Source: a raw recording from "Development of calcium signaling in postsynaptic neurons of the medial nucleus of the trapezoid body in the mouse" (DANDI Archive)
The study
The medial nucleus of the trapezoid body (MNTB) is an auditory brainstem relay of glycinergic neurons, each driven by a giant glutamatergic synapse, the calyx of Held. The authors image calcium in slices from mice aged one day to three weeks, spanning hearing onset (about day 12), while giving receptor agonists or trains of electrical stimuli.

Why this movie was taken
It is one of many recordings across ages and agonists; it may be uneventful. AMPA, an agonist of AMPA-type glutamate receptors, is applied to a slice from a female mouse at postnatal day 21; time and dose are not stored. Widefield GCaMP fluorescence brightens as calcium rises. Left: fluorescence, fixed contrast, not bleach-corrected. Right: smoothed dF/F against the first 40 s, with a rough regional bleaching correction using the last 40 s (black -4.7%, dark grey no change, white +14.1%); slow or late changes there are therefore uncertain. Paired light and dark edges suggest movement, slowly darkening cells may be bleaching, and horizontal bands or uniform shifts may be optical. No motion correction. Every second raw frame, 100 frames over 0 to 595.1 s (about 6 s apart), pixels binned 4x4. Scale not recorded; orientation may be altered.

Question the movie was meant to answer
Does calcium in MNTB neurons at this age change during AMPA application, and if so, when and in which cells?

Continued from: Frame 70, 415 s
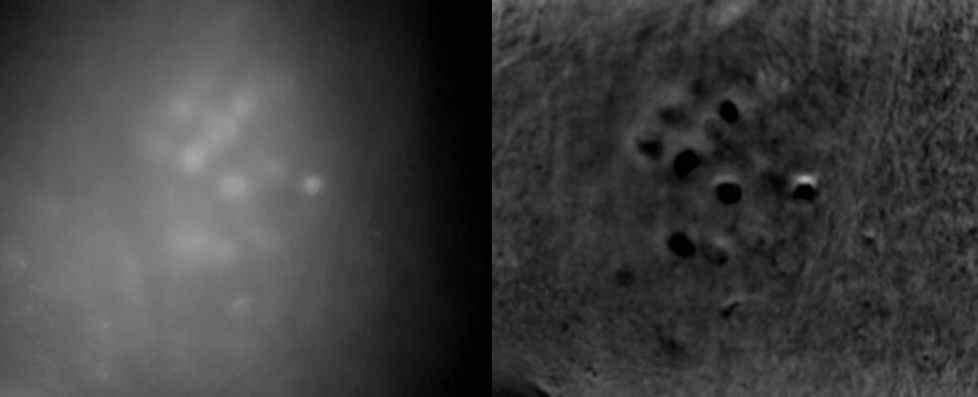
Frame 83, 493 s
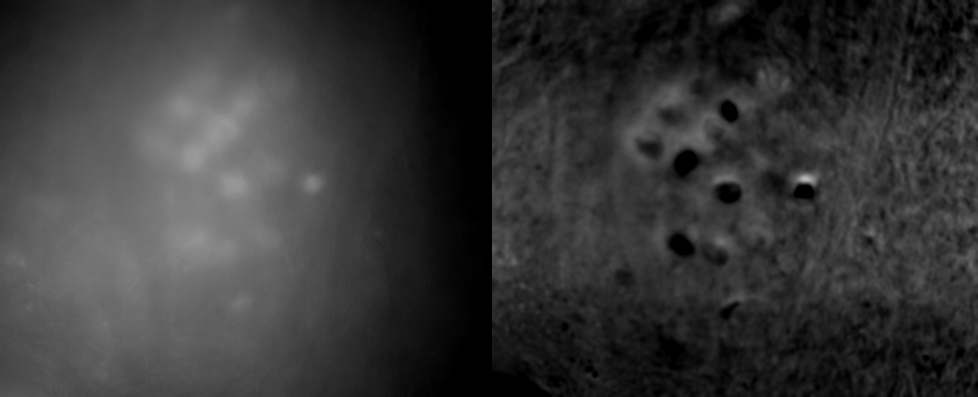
The MNTB neurons show no convincing second calcium response from 415 to 493 s; the slow change is a gradual paling of the upper cluster. It builds over tens of seconds and is strongest between the somata, whereas the AMPA response filled whole somata within about 12 s. Meanwhile the brightest cluster soma fades into its surroundings in the fluorescence, so defocus spreading its light outward is the likeliest cause.

The large former responder and the dim soma across the cluster from it do pale by roughly 1% between 415 and about 450 s, while distant tissue fades slightly. In the large soma this gain is about a sixth of its response near 160 s and fades only slowly, and the central soma and lower responders do not share it. Neighbouring blur is likelier than renewed AMPA-driven entry, but a small, slow calcium rise in these cells, neuropil or deeper cells cannot be excluded.

The cell at the cluster's lateral edge becomes less dark along with this haze, so it does not clearly gain calcium. At 421, 475 and 493 s, tissue toward two opposite slice margins darkens abruptly in broad bands, an optical change rather than calcium clearance.

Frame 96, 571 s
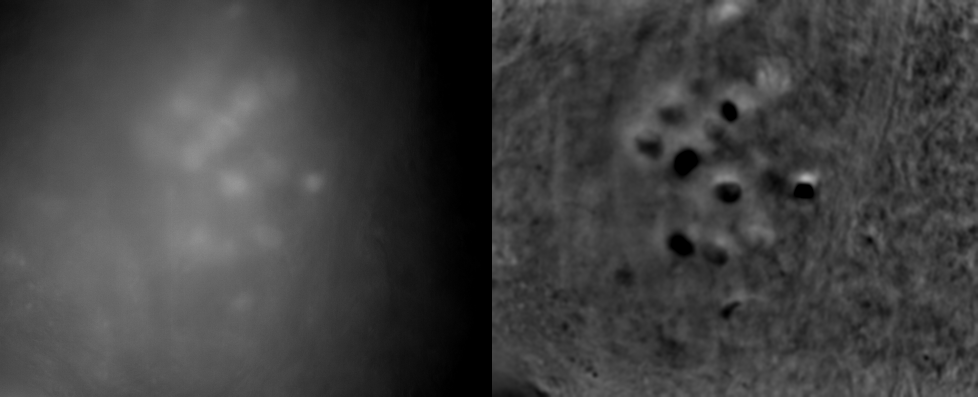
The MNTB neurons stay at rest from 493 to 571 s, with no second calcium response. The dark bands toward the slice margins are gone by 505 s, confirming that they were optical, and the broad tissue level then barely changes, although the slice keeps creeping in the same direction. Samples from about 555 s fall within the period used for bleaching correction, so the broad tissue level is pulled toward baseline there and cannot show that absolute calcium has returned to rest.

The pale patches at the cluster's upper edge and beside the lower responders become slightly clearer over tens of seconds, mostly by holding their brightness while the tissue around them fades. That fits slow focus or bleaching drift better than AMPA-driven entry, though a weak rise in deeper cells remains possible. The central soma's dark area shrinks slightly by 571 s beside a stronger light edge, suggesting displacement.

The somata that never clearly responded remain dark. The only convincing response is therefore still the transient that began by 150 s in a subset of neurons and had largely recovered by about 240 s.

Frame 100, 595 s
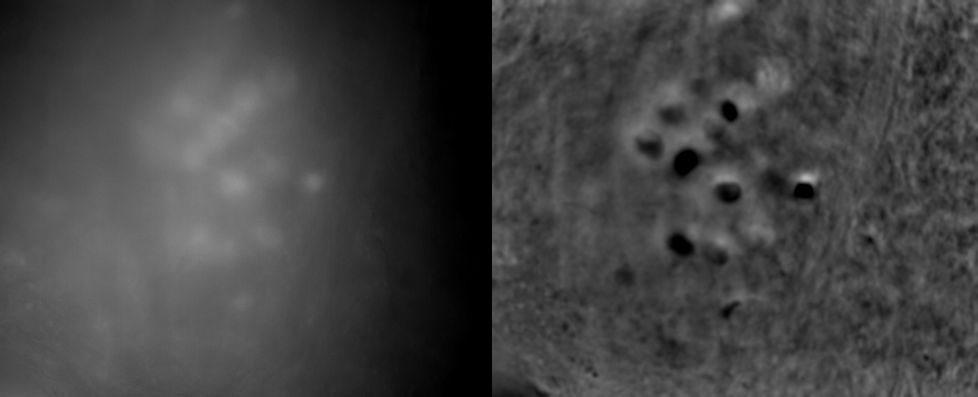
The MNTB neurons end the recording without a second calcium response: from 571 to 595 s no soma brightens on its own. The former responders hold nearly steady in dF/F. The slice still creeps in the same direction, and the brightest cluster soma and the isolated lateral soma keep losing contrast against their surroundings, so movement, defocus and bleaching have not ended. This whole stretch lies inside the period used for bleaching correction, so it rules out a new fast response but cannot show that absolute calcium is back at its starting level.

At this age, then, a subset of neurons took on calcium almost together between 144 and 150 s. Most somata stood out most from their surroundings at about 162 to 168 s, the tissue-wide signal peaked at about 174 s, and both had largely recovered by 240 s. That probably reflects AMPA-driven depolarisation and calcium entry, followed by washout, desensitisation or channel inactivation while the cells cleared the load. Without the application time, the link to AMPA remains an inference, and the cells that stayed dark cannot be called unresponsive, because bleaching or defocus could have hidden a weak rise.

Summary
MNTB principal neurons receive auditory input through the calyx of Held, whose glutamate opens AMPA receptors on the soma. Bath AMPA bypasses the calyx. Calcium can then enter through the receptors or through voltage-gated channels opened by depolarisation; maturing mouse MNTB neurons carry L-, P/Q-, N- and R-type channels [PMC3289649]. Buffers, pumps and exchangers oppose the rise.

The neurons showed no convincing response through 144 s, although the slice drifted and defocused. By 150 s several upper-cluster somata, the central soma and smaller lower-group cells took on calcium almost together. Most somata stood out most from their surroundings at 162 to 168 s; the tissue-wide signal peaked at about 174 s. Both then fell, the somata along roughly exponential courses with time constants of about 30 to 40 s, and the responders were near rest by 240 s. Washout, receptor desensitisation or calcium-channel inactivation could have let clearance overtake entry.

No second response was convincing up to 595 s. Later changes were mainly tissue movement, defocus, probable bleaching and field-wide optical shifts, with one slow, weak paling of the large responder at 415 to 450 s left unexplained.

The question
The movie answers this partly. Calcium clearly rose once in a subset of neurons: several upper-cluster somata, including the large responder, the central soma and lower-group cells. Onset fell between 144 and 150 s. The isolated lateral soma probably showed a small rise as well. The 168 s frame shows whole somata bright in dF/F, and the 240 s frame shows their recovery.

Two other slices of this age given AMPA also had somata rising within about a sample of 150 s, which supports a shared application schedule. With no stored time or dose, causation remains inferred. The brightest cluster soma and the large lower soma showed no clear rise, yet defocus or bleaching could hide a weak one.

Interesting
1. Neighbouring somata differed: the large upper-cluster responder filled with calcium while the adjacent brightest soma did not. I am fairly sure of the difference as recorded, less sure of its cause. In other slices, injured neurons filled with GCaMP do not join evoked activity [PMC11232372], so the brightest soma may be unhealthy; receptors or channels may also differ. Repeat with focus tracking, a calcium-insensitive reference label and a viability dye, then puff AMPA on each cell and record its current.

2. The main responders peaked and recovered with similar timing, but the lower responder beside the large dark soma gained early and peaked only at 174 to 180 s. Drug access, a second phase of entry or a deeper overlapping cell could explain it. Confidence is moderate. Time the drug application, block desensitisation with cyclothiazide, and separately block calcium channels.

3. Tissue across the field brightened in the same sample as the somata, peaked several seconds later and faded smoothly with them, perhaps reflecting calcium in dendrites or deeper cells. Confidence is low: scattered light overlaps, the slice shifted slightly at the same time, and in another AMPA recording the whole field stepped up before any soma responded. Two-photon imaging would separate the sources; tetrodotoxin would test whether spiking contributes.

